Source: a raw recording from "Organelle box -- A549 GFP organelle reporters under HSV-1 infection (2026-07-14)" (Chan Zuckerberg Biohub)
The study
Live A549 human lung adenocarcinoma cells, each well carrying one GFP-tagged organelle marker, were left uninfected or given mCherry-tagged herpes simplex virus 1 (HSV-1) at MOI 3 and imaged on a spinning-disk confocal. With this marker there are 32 infected fields (wells C2, D2) and 18 uninfected fields (A2, B2).

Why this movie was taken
It is one infected field of a systematic collection, not chosen for what it shows. Top left: GFP-tagged EDC4 (P-body marker), but the name is doubtful: the pattern matches ATG101 (autophagosome formation sites) on other plates, so lines may have been swapped. Top right: label-free phase, one plane. Bottom left: the virus's mCherry, which fills infected cells, one plane. Bottom right: Hoechst (DNA), one plane. Seven frames, at 0, 3, 6, 9, 12, 15 and 18 h after virus was added; 0.351 µm per pixel. GFP is a maximum projection that may not span the full cell depth. Fluorescence is reduced in size, shown at gamma 0.7 with fixed contrast, and can saturate. Bleaching, drift and focus are uncorrected. Cells can move, divide or detach unseen between frames.

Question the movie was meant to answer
Do the GFP marker, cell shape, viral mCherry and DNA stain change over 18 h after HSV-1 is added, and if so when and in which cells?

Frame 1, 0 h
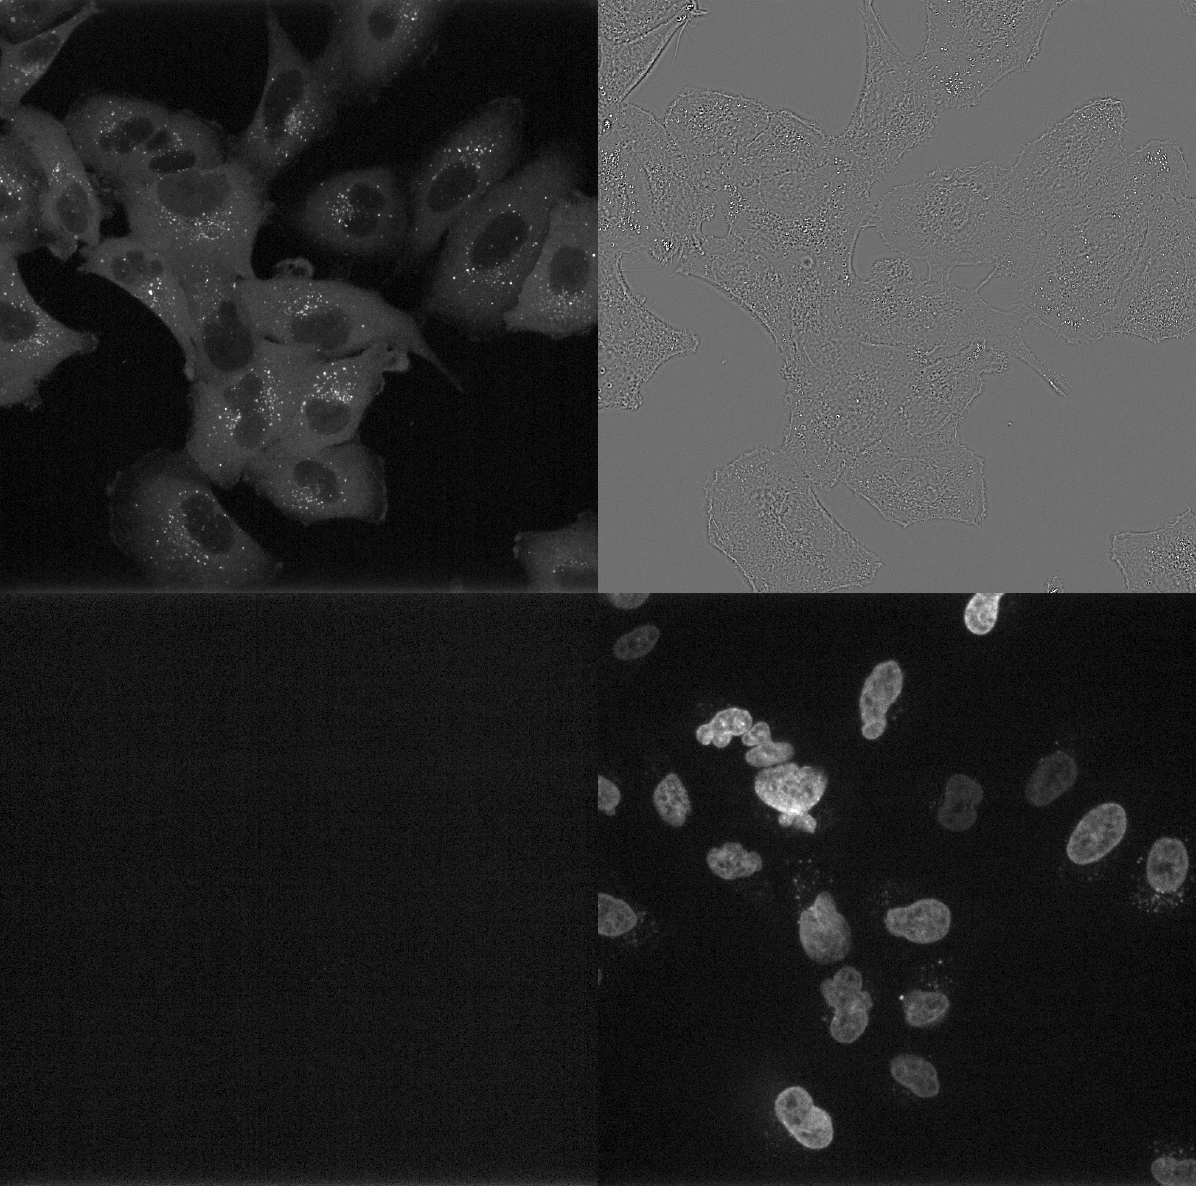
These A549 cells are at rest before any detectable viral gene expression: they lie flat and spread in loose islands, with thin edges and long tapering tails, and no viral mCherry rises above background. HSV-1 fuses with the cell, its capsid travels along microtubules to a nuclear pore, and the DNA enters the nucleus, where viral genes are switched on in a cascade and genomes replicate in compartments that push host chromatin aside. A reporter made from the viral genome therefore needs hours to appear, so its absence now does not show which cells have taken up virus.

The GFP-tagged protein is mostly dissolved in the cytoplasm and largely kept out of the nucleus, with a fraction gathered into small puncta, often clustered beside the nucleus. If it is EDC4, the puncta are P-bodies, condensates of mRNA-decapping machinery; if ATG101, they are sites where the ULK1 complex starts autophagosomes. HSV-1 interferes with both mRNA turnover and autophagy, so either could respond.

Hoechst shows textured interphase chromatin, but several nuclei are already lobed or fragmented into small pieces, probably from faulty divisions in this cancer line. That irregularity predates infection and must not be counted later as viral damage.

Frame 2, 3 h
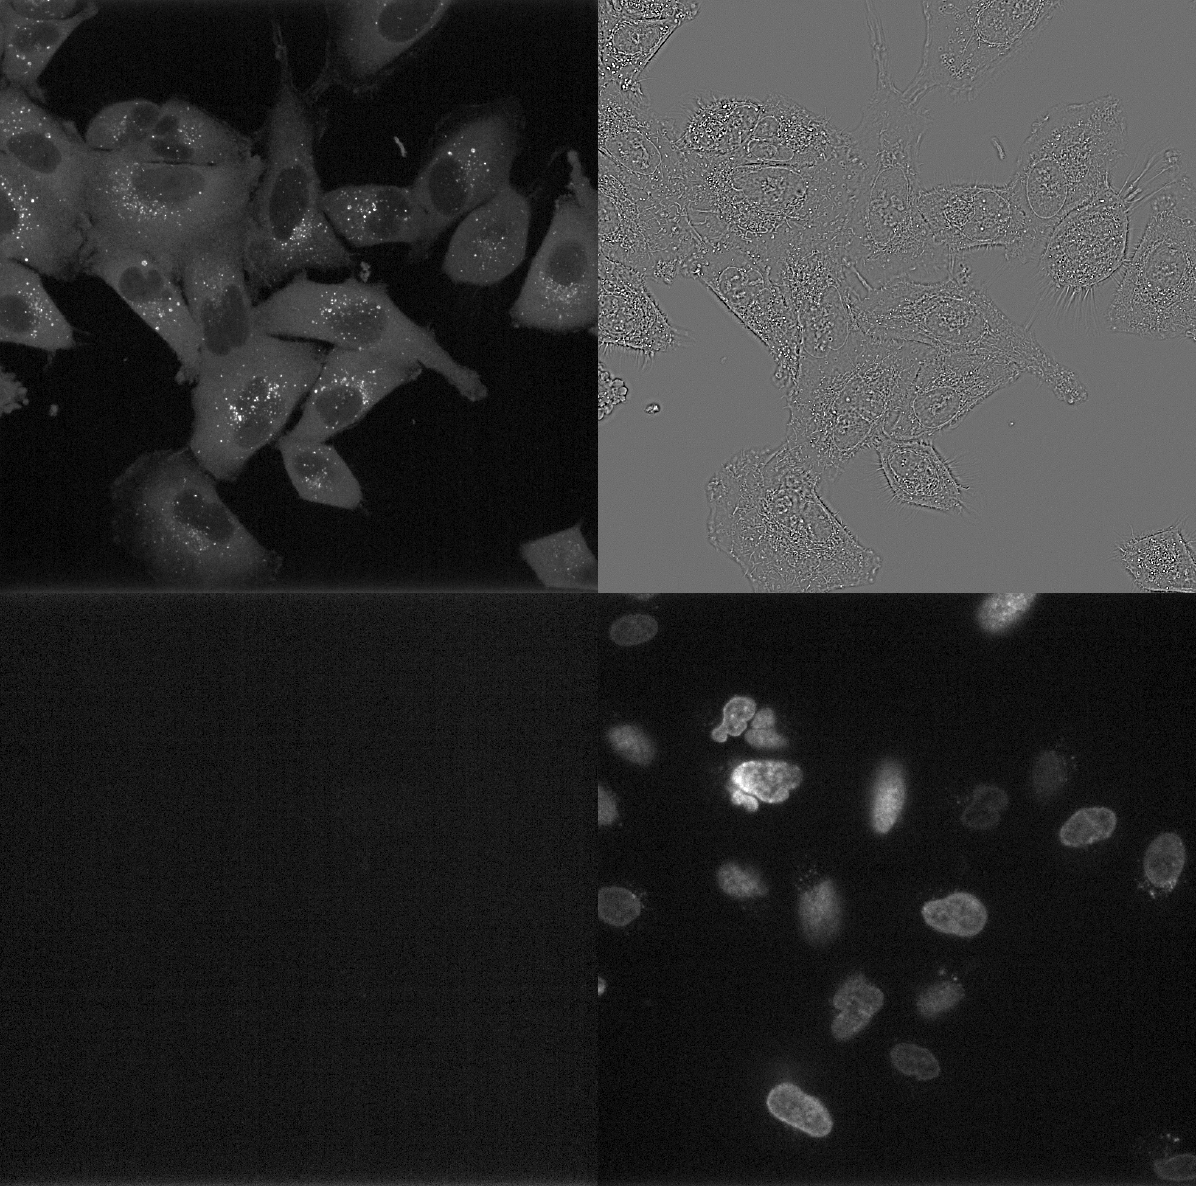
Several A549 cells are pulling in their edges while others keep crawling, and viral gene expression is only just reaching detection. One compacted cell, beside the long-tailed cell of the central island, shows mCherry marginally above background across its outline; neighbours with equal or brighter GFP do not, so bleed-through is unlikely. The large spread cell on the right of the field has shrunk to a compact polygon, and the cell at the foot of the central island has drawn away from its neighbours, both still mCherry-negative. Both bristle with fine retraction fibres, so the cell bodies are contracting while some adhesions hold. In the first cell the nuclear outline has fallen from about 340 to 230 µm² and is creased, as expected when a flattened nucleus loses tension from a spread cytoskeleton. HSV-1 can loosen adhesion and remodel actin. Cells in two uninfected fields covered more ground over the same 3 h, which favours an effect of infection over ordinary motility, although handling of the inoculum is not excluded.

The GFP puncta persist beside most nuclei, so neither candidate structure has been broadly dismantled. Several nuclei look smooth, probably because they now sit outside the single focal plane as cells thicken or focus shifts, so this is not evidence of viral chromatin remodelling.

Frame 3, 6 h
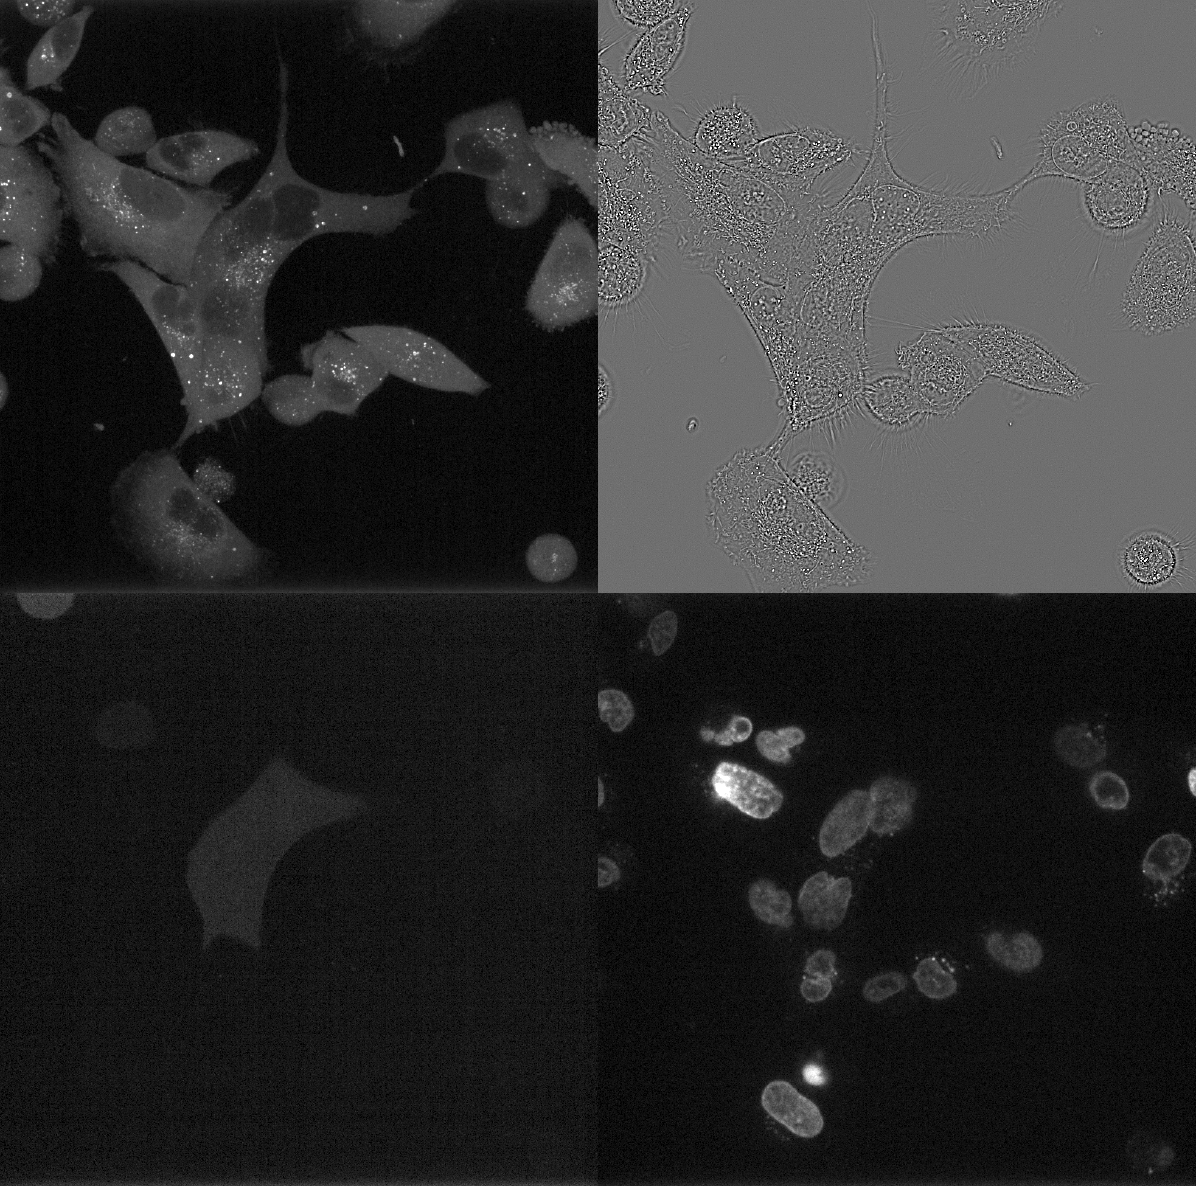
Viral gene expression is now plain in a few cells, and the virus is probably fusing neighbouring A549 cells. mCherry appears in two rounded cells toward the upper left and, evenly, through one large central body that holds about three nuclei. No boundary in mCherry or GFP divides these nuclei, and three separate cells lay here at 3 h, among them the one that was first to show faint mCherry, so a shared cytoplasm fits better than failed division. Overlapping cells are not fully excluded. HSV-1 can cause such fusion when gB, gD and gH/gL reach the cell surface, especially in syncytial strains.

Rounding has spread and outpaces the reporter: the cell that contracted by 3 h is now nearly spherical, and both it and a rounded cell near the lower corner carry mCherry barely above background. The cell-covered area has shrunk by about a quarter since 0 h while cells in uninfected fields kept spreading, which weakens ordinary motility as the cause. A small, probably dying, body with condensed DNA sits beside the lowest cell, which stays flat and mCherry-negative.

GFP puncta persist between the fused nuclei, so early viral expression has not dissolved them. Rim-like Hoechst in some nuclei is only suggestive of displaced chromatin.

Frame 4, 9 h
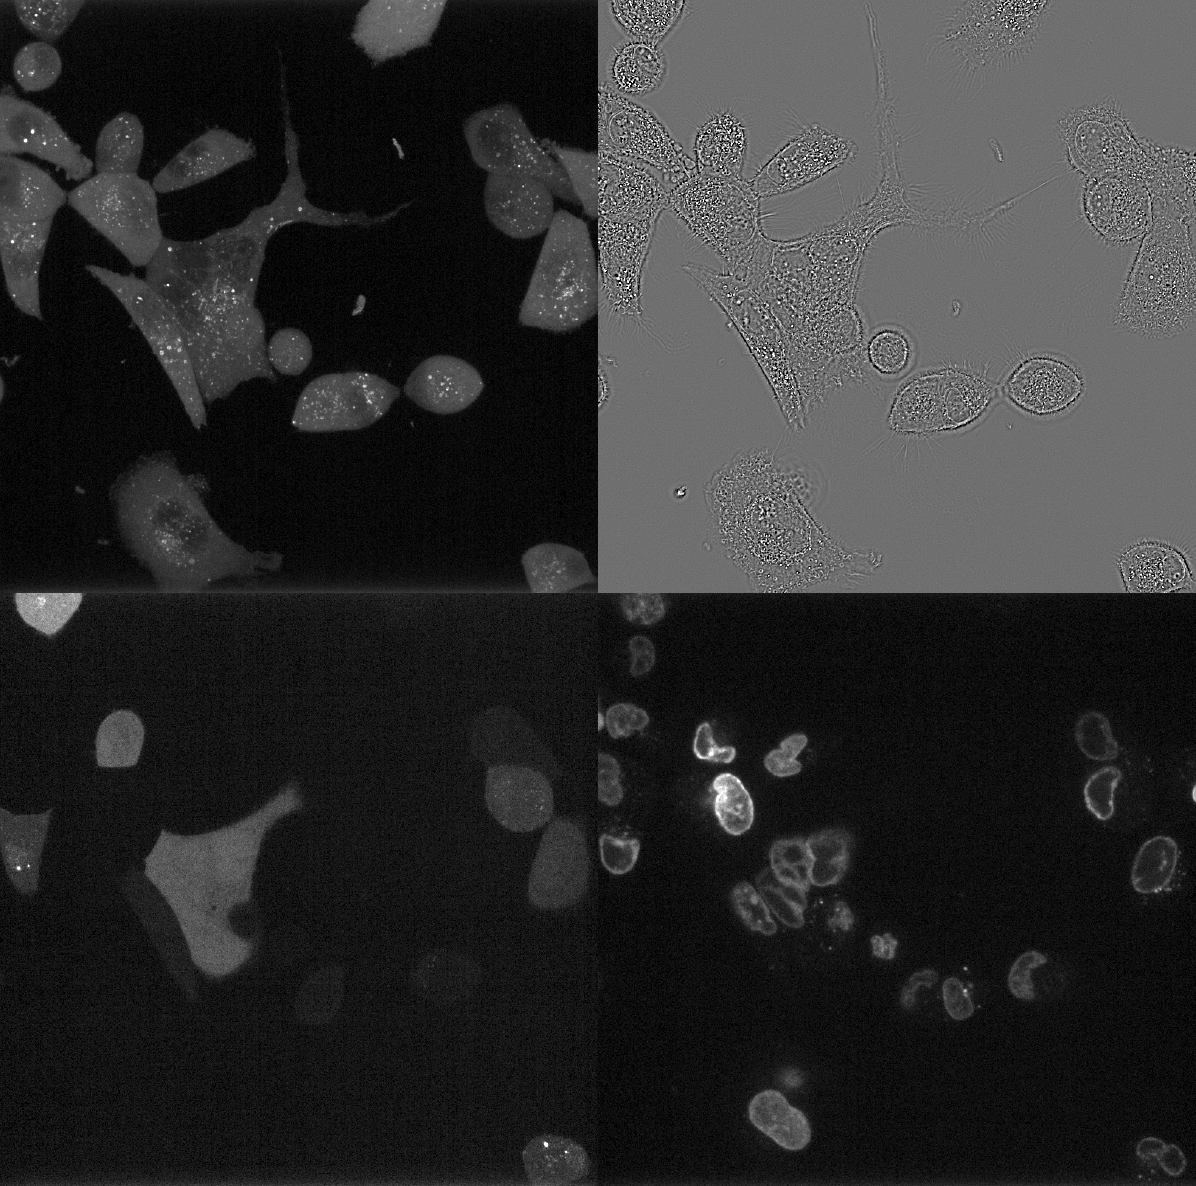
Infection has moved into widespread gene expression and probably viral DNA replication. mCherry has strengthened in the syncytium and is now detectable in many more cells; the rounded lower-corner cell, barely positive at 6 h, is now clear. Chromatin is plainly pushed aside: nuclei along the right have become thin Hoechst rims or crescents, and those gathered in the syncytium are split by DNA-bright partitions around dark spaces. Enlarging viral replication compartments displace chromatin this way in other cell types (PMC6832731), though no viral DNA label confirms it here. The flat, mCherry-negative lowest cell keeps an evenly filled nucleus.

The large cell beside the syncytium has contracted without detectable mCherry, so contraction again precedes the reporter. The cell with a two-lobed nucleus at the foot of the syncytium is gone, and two small bodies with clustered nuclear fragments lie there: one fills an mCherry-poor gap in the syncytium, the other is rounded just outside. That cell has probably divided abnormally, but the division was not seen. Fusion remains selective, since neighbouring spindle and paired cells keep distinct mCherry levels.

GFP puncta persist but have scattered through the syncytium and the contracted cell, probably as their interiors reorganise.

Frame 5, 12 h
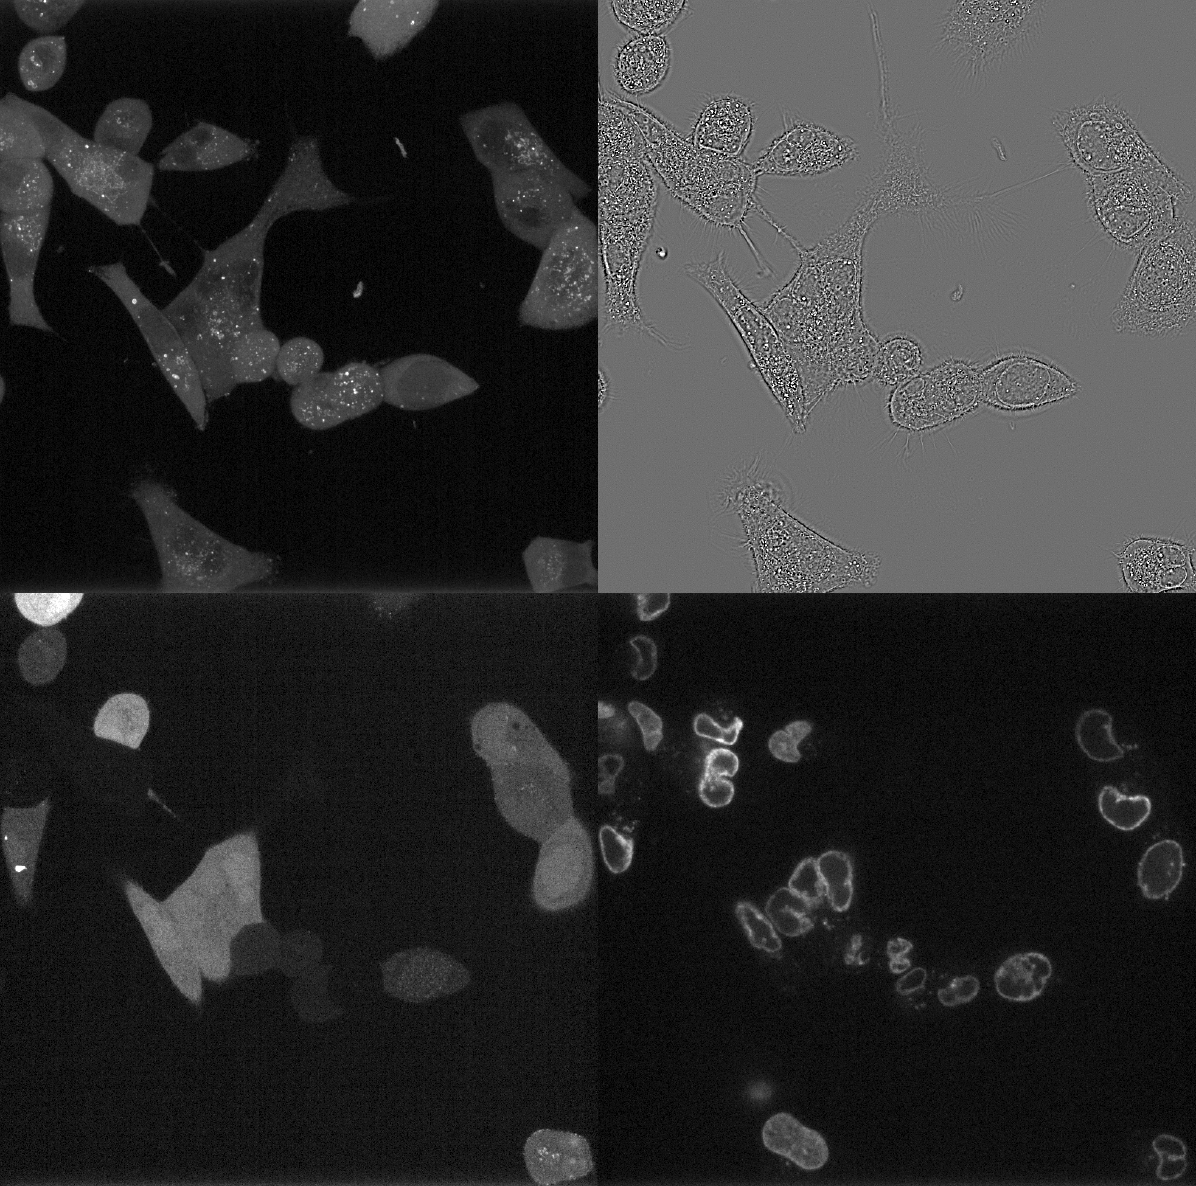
Infection is advancing, and a second pair of A549 cells has probably fused. The contracted cell has pulled away from the syncytium, trailing tethers, and is now continuous in GFP with the neighbour from which a gap divided it at 9 h. A trace of mCherry, barely above background, runs along the whole joined body, although overlap is not excluded. Its two nuclei differ: one has become a bright, notched Hoechst rim, the other stays filled. Chromatin can thus be displaced while the reporter is scarcely detectable.

The spindle cell, much dimmer than the syncytium at 9 h, now slightly exceeds it in mCherry. It keeps its outline, so its own viral expression is a better explanation than mixing. Among the cells on the right the uppermost has overtaken the middle one. The two small bodies with fragmented nuclei are both weakly positive, at similar levels and far below the syncytium beside them.

Hoechst rims sharpen in many nuclei. The flat lowest cell narrows but keeps evenly filled chromatin.

In the right-hand cell of the lower pair, mCherry rises as GFP puncta nearly disappear; its neighbour keeps many. This could mean dispersal of the tagged structure or puncta leaving the imaged depth, and is not a general response.

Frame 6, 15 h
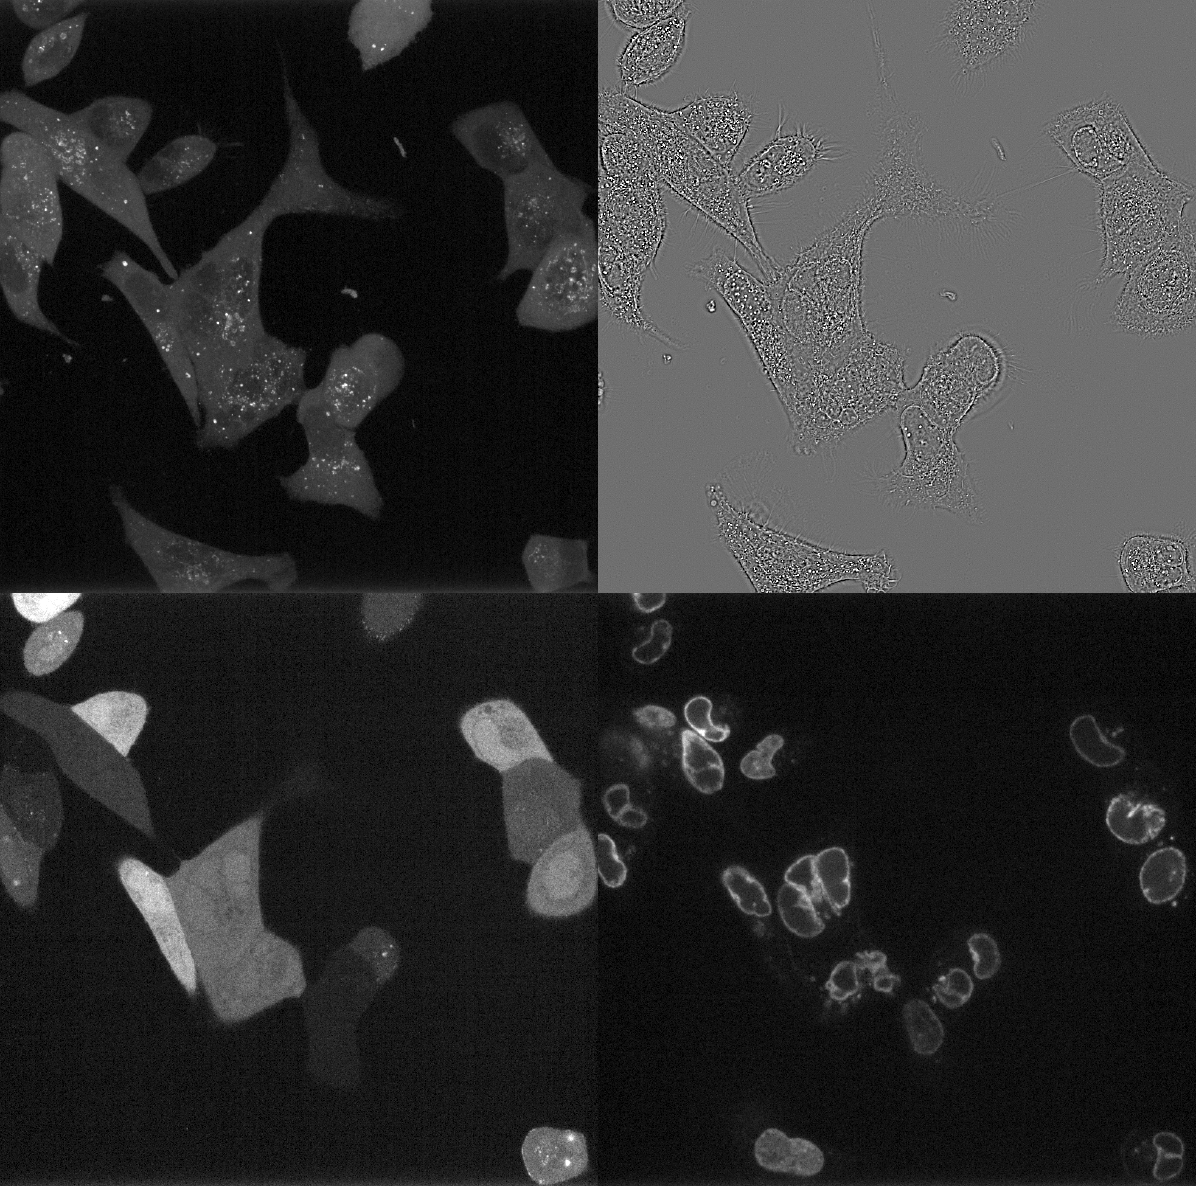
Viral expression is rising at different rates from cell to cell. The spindle cell now far outshines the syncytium across a sharp boundary, and the uppermost cell on the right far outshines the middle one, so touching infected cells can keep separate cytoplasms.

The syncytium, by contrast, has probably absorbed both small bodies. At 12 h each carried less than a fifth of its background-corrected mCherry; in their place a flat lobe with fragmented nuclei now matches the syncytium closely, with no clear boundary. Mixing explains this well, though the moment of fusion was missed.

The body made from the contracted cell and its neighbour is now clearly mCherry-positive and nearly even along its length, which supports shared cytoplasm. One nucleus is partitioned and the other still filled, so the two may have been infected at different times. This body has extended toward the syncytium, and part of the lower group has spread, so contraction is not necessarily terminal.

The flat lowest cell stays mCherry-negative with filled chromatin. GFP puncta persist even in strongly expressing cells, arguing against wholesale loss of the tagged structure, but the mCherry-brighter cell of the lower group, probably the one that had lost them by 12 h, still shows almost none.

